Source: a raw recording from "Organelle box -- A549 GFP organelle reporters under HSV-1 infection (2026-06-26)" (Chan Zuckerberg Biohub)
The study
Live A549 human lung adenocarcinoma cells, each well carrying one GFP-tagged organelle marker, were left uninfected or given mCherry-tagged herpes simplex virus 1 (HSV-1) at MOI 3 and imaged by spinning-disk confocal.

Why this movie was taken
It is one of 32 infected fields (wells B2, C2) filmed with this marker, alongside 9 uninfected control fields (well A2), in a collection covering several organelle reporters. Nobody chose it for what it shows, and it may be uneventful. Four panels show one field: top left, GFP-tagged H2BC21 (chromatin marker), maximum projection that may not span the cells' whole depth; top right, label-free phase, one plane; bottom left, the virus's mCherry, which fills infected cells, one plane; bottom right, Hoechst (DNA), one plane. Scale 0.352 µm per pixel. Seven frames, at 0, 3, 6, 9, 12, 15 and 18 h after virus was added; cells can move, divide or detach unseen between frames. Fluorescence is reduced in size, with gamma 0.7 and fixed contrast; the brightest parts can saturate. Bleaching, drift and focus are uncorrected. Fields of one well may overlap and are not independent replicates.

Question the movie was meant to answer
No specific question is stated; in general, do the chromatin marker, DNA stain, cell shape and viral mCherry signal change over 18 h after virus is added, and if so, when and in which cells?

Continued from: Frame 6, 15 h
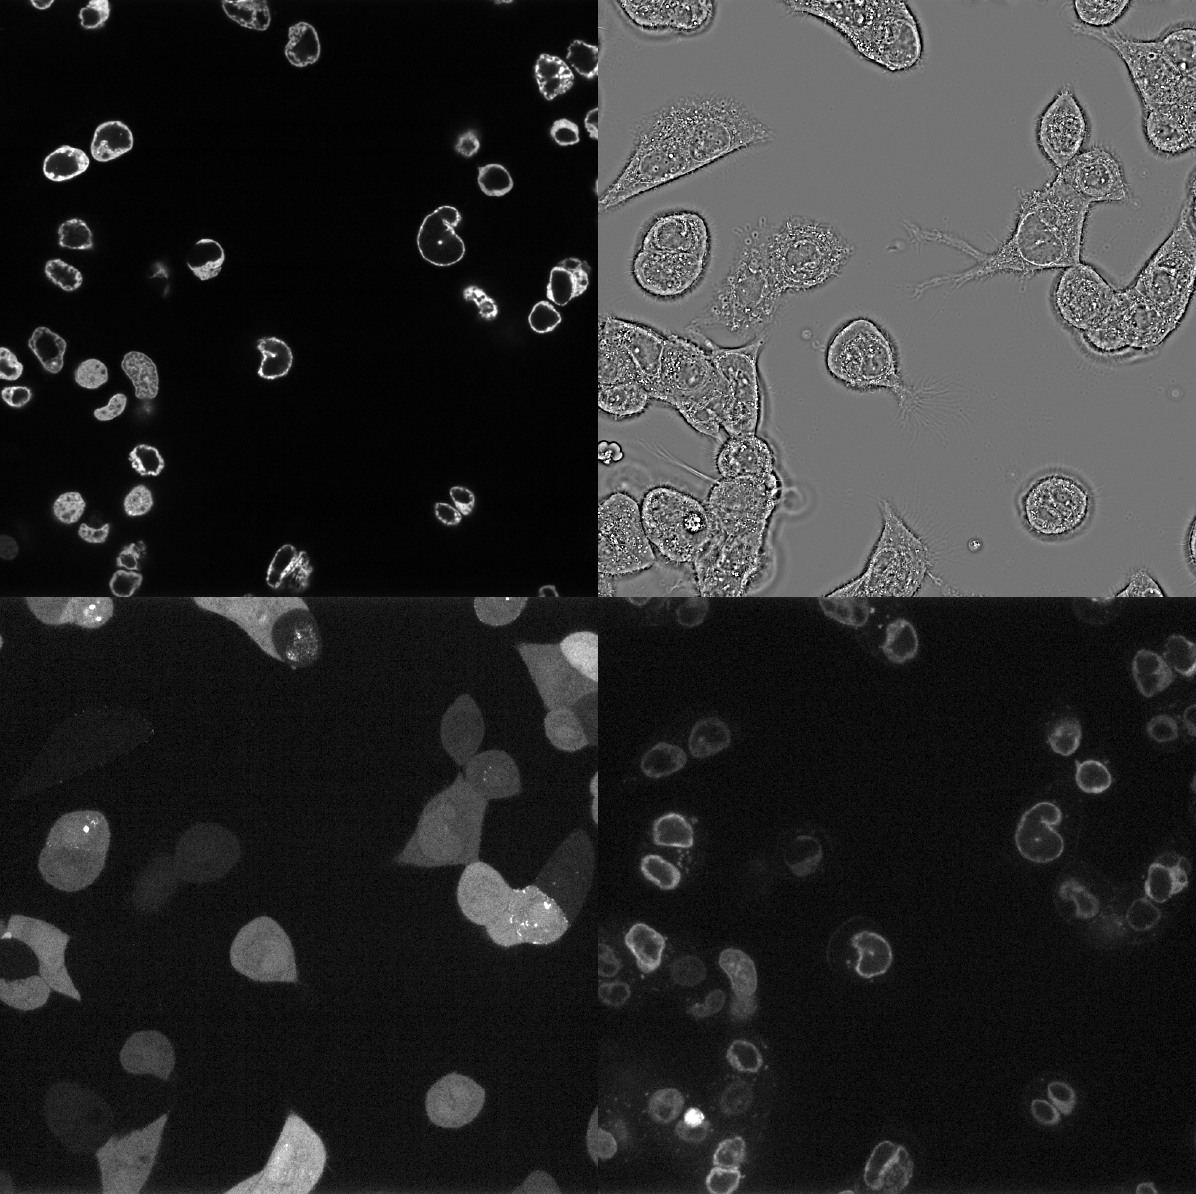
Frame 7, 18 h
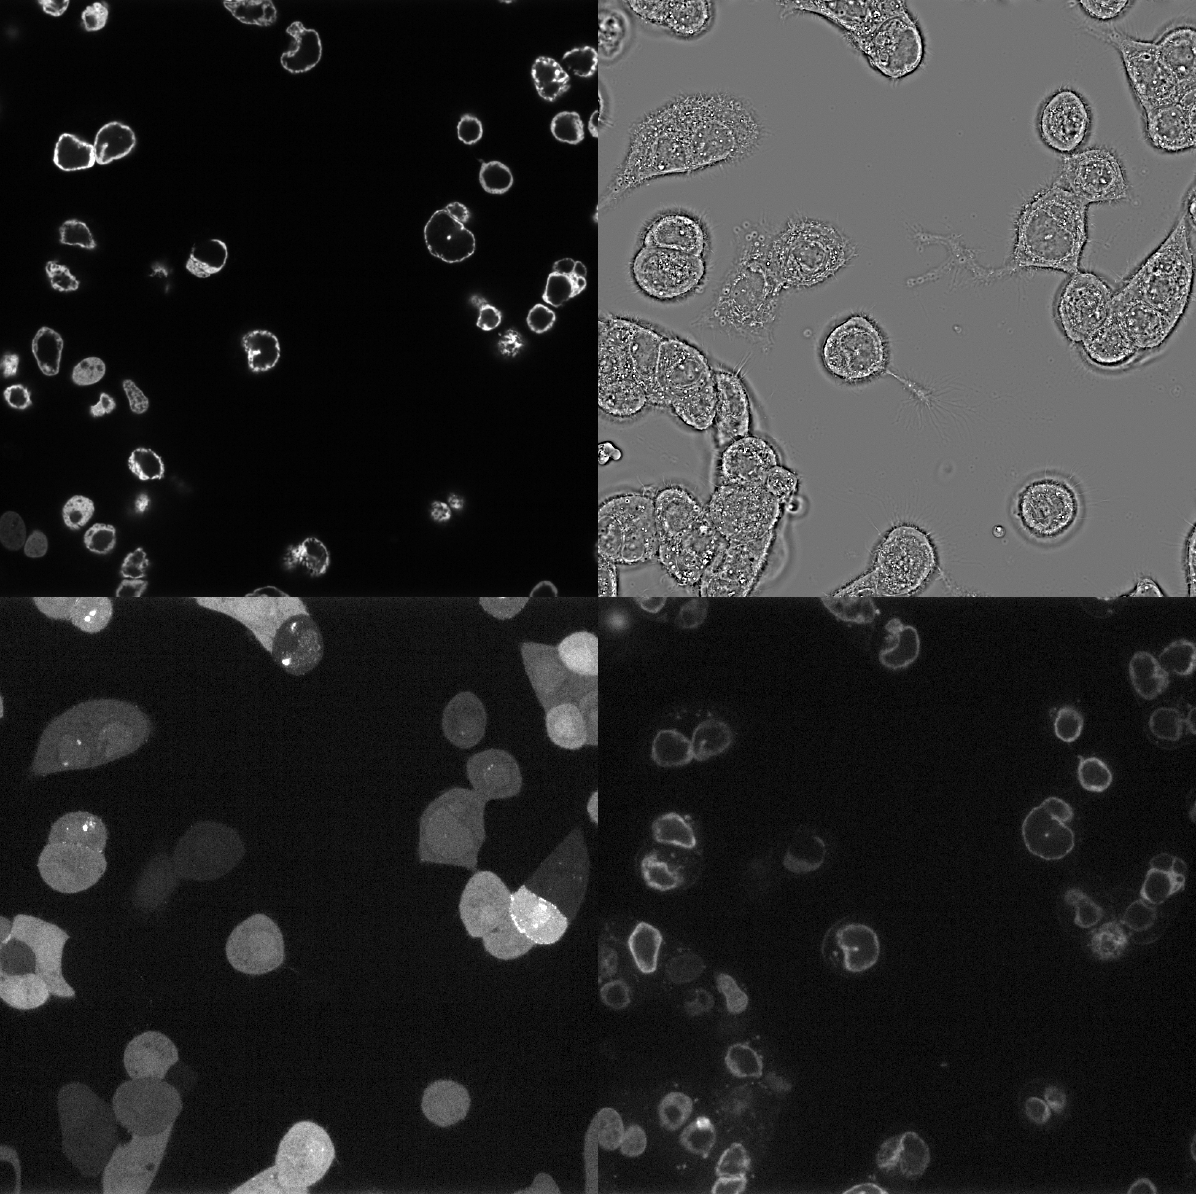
Reporter expression now strengthens in late cells while the early cells round up. The upper-left pair's H2BC21 and Hoechst thin to near-continuous rims and mCherry rises several-fold, so most of its reporter accumulates after chromatin is displaced. mCherry shows no boundary between the two nuclei, so this "pair" is probably one binucleate or fused cell.

The former spindle cell balls up on a thin tether, the lower central cell rounds, and the central cell pulls in, leaving thin arms attached. These cells are losing adhesion but keep their mCherry, so lysis is not evident. One right-hand cluster cell becomes the brightest in the field, dotted with puncta. Several nuclei show clumped H2BC21. In the cluster, one is clumped in Hoechst too, so its chromatin may be breaking up or seen face-on; in the lower-right round cell a Hoechst rim persists, so a different imaged surface is likelier.

In the lower island more cells become positive, and the nuclei mottled at 15 h in the mCherry-positive cell now have central holes: here reporter came first. Some nuclei nearby stay filled, so late or absent infection persists. The Hoechst-bright body shrinks and its crescent nucleus rounds out and hollows, fitting digestion of engulfed debris or its movement out of focus.

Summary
HSV-1 delivers its DNA to the nucleus, and viral genome replication there probably pushes host chromatin aside; in other work, H2B is displaced from viral compartments to the nuclear periphery as they expand (PMC6832731). At 0 h the A549 cells were flat, with mottled interphase chromatin and no detectable mCherry. By 3 h the isolated cells had contracted, with only a trace of mCherry in the right-hand cluster. At 6 h mCherry was clear mostly in these cells, and their H2BC21 and Hoechst had withdrawn to rims and strands. By 9-12 h the central and former spindle nuclei had regained roughly their starting outlines as thin chromatin shells, mCherry had brightened, and hollowing had reached the island. At 15 h chromatin in the upper-left cell was displaced while its mCherry was just detectable; by 18 h its mCherry was clear. Early infected cells alternately spread and rounded, and several were round at 18 h with mCherry retained, so lysis was not evident. Some island nuclei stayed filled, so the response was asynchronous. Replication compartments are inferred, because no viral replication protein was labelled.

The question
This movie answers partly: all four readouts change, but at different times in different cells. Shape changes first: cell-covered area falls about 9% by 3 h and 22% by 6 h, then levels off. It also falls in two other infected fields, but rises in three uninfected fields, where nuclei stay filled, mCherry stays blank and some cells still divide at 18 h. Contraction is thus infection-linked, not just handling, although it does not identify infected cells one by one. H2BC21 and Hoechst move to the rim together, clearly by 6 h in isolated cells, by 9-12 h in several island cells and by 15 h in the upper-left cell. mCherry is traceable from 3 h in one cluster, clear from 6 h and spreads through 18 h. Displacement and first faint mCherry usually appear in the same interval, so their order is mostly unresolved. Three-hour gaps, few fields and one control well limit timing and causal claims.

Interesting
1. Chromatin displacement and reporter level are loosely coupled. The upper-left cell is extensively hollowed at 15 h with barely detectable mCherry, whereas a lower-island cell is plainly positive at 15 h with mottled nuclei and gains central holes only at 18 h. Differences in viral dose, replication onset or reporter production could explain this. Confidence is high for the contrast, low for the cause. Test with faster imaging, tagged ICP4 or ICP8, and a viral polymerase inhibitor.

2. A faintly positive cell with clumped chromatin at 6 h gives way to two adjoining cells at 9 h. These remain dim through 18 h, although one nucleus shows chromatin displaced to one side. The two touching round cells, which probably divided before 3 h, also start dim but approach the central cell's level by 18 h. Division during infection may dilute or delay viral expression; in other work, HSV-1 gene expression depended on cell-cycle stage, and most infected cells that divided became non-permissive (PMC5750403), unlike the hollowed cells here. Confidence is moderate for division and low for the effect. Test by tracking divisions every few minutes and comparing reporter kinetics with undivided cells.

3. One small H2BC21 focus persists inside the central cell's emptied nucleus from 9 to 18 h. Single-plane Hoechst shows it too, so it contains DNA and is unlikely to be only a rim fold seen in projection; chromatin at a nucleolar remnant is possible. Confidence is high for its presence, low for its identity. Test with z-stacks and nucleolin or centromere labelling.

